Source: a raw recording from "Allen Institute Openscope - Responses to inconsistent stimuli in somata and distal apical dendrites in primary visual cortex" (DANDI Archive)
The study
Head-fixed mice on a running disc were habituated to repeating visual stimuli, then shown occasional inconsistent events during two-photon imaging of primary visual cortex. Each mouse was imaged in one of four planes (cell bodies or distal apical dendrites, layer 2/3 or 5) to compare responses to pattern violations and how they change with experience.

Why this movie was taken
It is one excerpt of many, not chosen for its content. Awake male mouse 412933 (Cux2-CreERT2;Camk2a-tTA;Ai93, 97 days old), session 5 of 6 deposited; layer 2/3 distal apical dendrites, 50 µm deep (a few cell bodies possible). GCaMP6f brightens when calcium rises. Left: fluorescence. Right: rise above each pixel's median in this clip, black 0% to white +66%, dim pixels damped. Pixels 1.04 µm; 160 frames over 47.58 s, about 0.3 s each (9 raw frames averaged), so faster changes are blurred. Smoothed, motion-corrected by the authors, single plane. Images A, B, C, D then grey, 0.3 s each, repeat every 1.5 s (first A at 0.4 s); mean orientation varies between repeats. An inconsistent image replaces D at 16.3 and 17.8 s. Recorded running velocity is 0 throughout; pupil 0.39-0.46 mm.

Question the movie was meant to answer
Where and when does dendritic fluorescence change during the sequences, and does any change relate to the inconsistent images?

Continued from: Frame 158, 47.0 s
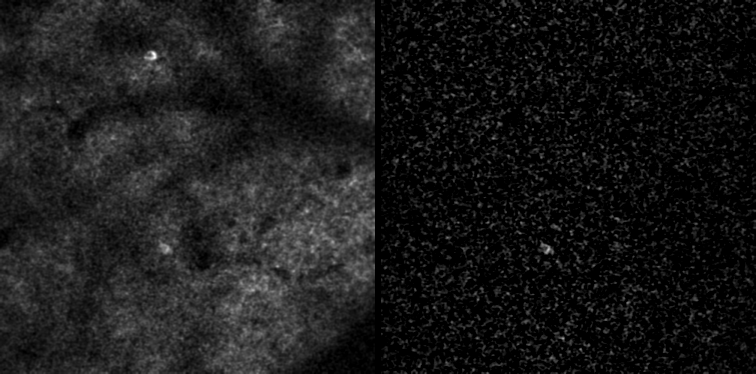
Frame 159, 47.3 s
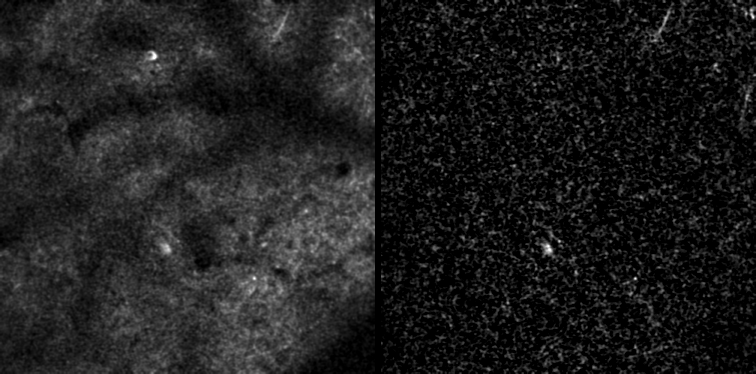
Several separate tuft structures become active together as B follows A, and the compact profile beside the large vessel recovers instead of continuing to clear. Its weak, uneven patch at 47.0 s is brighter and fuller by 47.3 s, with a faint process beside it, so renewed spiking or dendritic input probably added calcium before the previous rise had gone.

A branch at the field's edge, close to the beaded branch of 6.6-7.2 s and distinct from the long oblique one, brightens along its visible length within one sample, as a dendritic or back-propagating spike could do. A fainter process and a small cluster near the adjoining edge also rise, as does a micrometre-scale spot beyond the large vessel, perhaps a spine or a cut branch.

The diffuse neuropil brightens at the same moment by about 7% from the previous sample, one of its largest steps, in the part of the cycle where it usually rises. Shared visual drive is therefore a likely background to this spread. The profile's gain is several times larger than the neuropil's, so it is not just that background.

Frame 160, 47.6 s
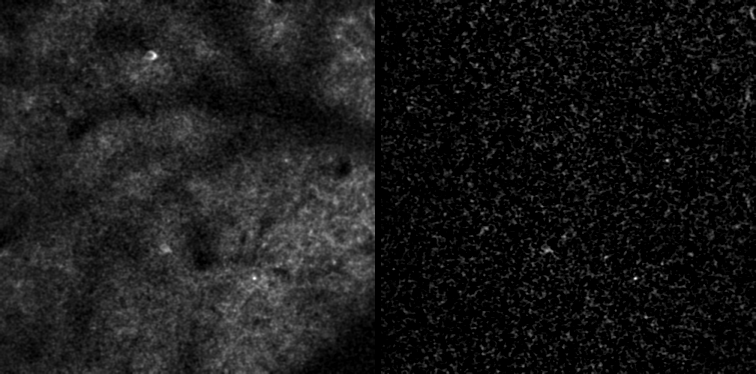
The tuft activity seen in B collapses within one sample as C begins, leaving mainly two small sites active. The compact profile beside the large vessel drops back to a weak, uneven patch and loses its faint process. The branch at the field's edge disappears along its whole visible length, while the cluster near the adjoining edge is dimmer but still above its median. Rapid calcium clearance and GCaMP6f unbinding after a brief spike could do this in thin branches, and the steady ring and vessels give no sign of a depth change, so the profile's rise and fall between 47.0 and 47.6 s is best read as a short second calcium entry.

The micrometre-scale spot stays bright in the same place, perhaps a spine or cut branch with continued input or slower clearance. Scattered new spots are too weak to interpret. The diffuse neuropil falls early this time, and the branches that favoured late C stay silent, showing again that the image sequence biases when these structures are active without driving them in every cycle.

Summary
These distal apical tufts of layer 2/3 neurons collect synaptic input near the brain surface. Local dendritic events or back-propagating spikes raise their calcium, and GCaMP6f cannot tell these sources apart. Throughout the clip a few branches at a time brightened, mostly for under a second, while the diffuse neuropil pulsed weakly with the image cycle.

The same structures returned repeatedly. A compact profile beside the large vessel, a small cell body or thick dendrite, rose at 0.0, 0.6, 9.6, 12.9, 14.4, 18.9, 22.1, 23.3, 29.6, 46.4 and 47.3 s. A pair of segments by the small round vessel fired together at 0.0, 4.8, 10.2, 19.8, 42.2 and 45.5 s, and an oblique branch with the segment beyond it at 1.8, 10.2, 19.8 (weakly), 27.5, 28.7 and 40.4 s. A local group beside the large vessel fired strongly at 20.0-20.3 and 41.6 s and weakly at 4.2, 23.6, 29.6 and 37.1 s. The steady structures changed no more than noise, so depth shifts are not needed to explain these bursts, though very small ones cannot be excluded.

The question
The movie answers this in part. Fluorescence does follow the sequence. The diffuse neuropil is about 2.5% brighter in B and C than in A, in nearly every cycle. The change scales with tissue brightness, although a small rise in the darkest area leaves some stray light possible. Another mouse watching the same kind of sequence shows a 1.5 s pulse; this mouse watching flowing squares does not. Single branches respond in few cycles, but their onsets cluster by phase more than chance: the segment hugging the small round vessel began between A and B in all six main episodes, and the local group late in C in five of six. The oblique branch shows no single preferred phase. Samples average 0.3 s, so images cannot be separated exactly.

Neither inconsistent image drew a visible response. All samples during and just after the first (16.2-16.8 s), and those at 17.7 and 18.0 s for the second, were silent, with only weak rises at 18.3 s and no neuropil rise. The neuropil pulse was already weak in both cycles before the image changed, and large in the next (18.9 s). Two events cannot exclude a small or delayed effect, and many ordinary D periods were as quiet.

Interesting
The local group, the pair and the oblique branch each kept the same members over tens of seconds. Each may be one neuron's tuft invaded by back-propagating spikes, or neurons sharing input. In slices, such spikes raise calcium in some layer 2/3 branches and fail in their sisters (PMC8979587), so weak and strong episodes could differ in how far spikes spread. I am confident of the recurrence, less of its cause. Fast volumetric imaging with sparse labelling and somatic recording would test it.

Branches had preferred phases but skipped most cycles. The mean orientation varied between repeats, so a branch may need both the right image and the right orientation. Confidence is moderate, with few episodes per branch. Sorting many cycles by orientation would test this.

The steady ring or crescent never showed a convincing calcium rise. It might be a cell body with a dark nucleus, silent or overfilled with indicator, or unrelated autofluorescence. Confidence in its identity is low. A depth stack, spectral imaging and a nuclear label would distinguish these.

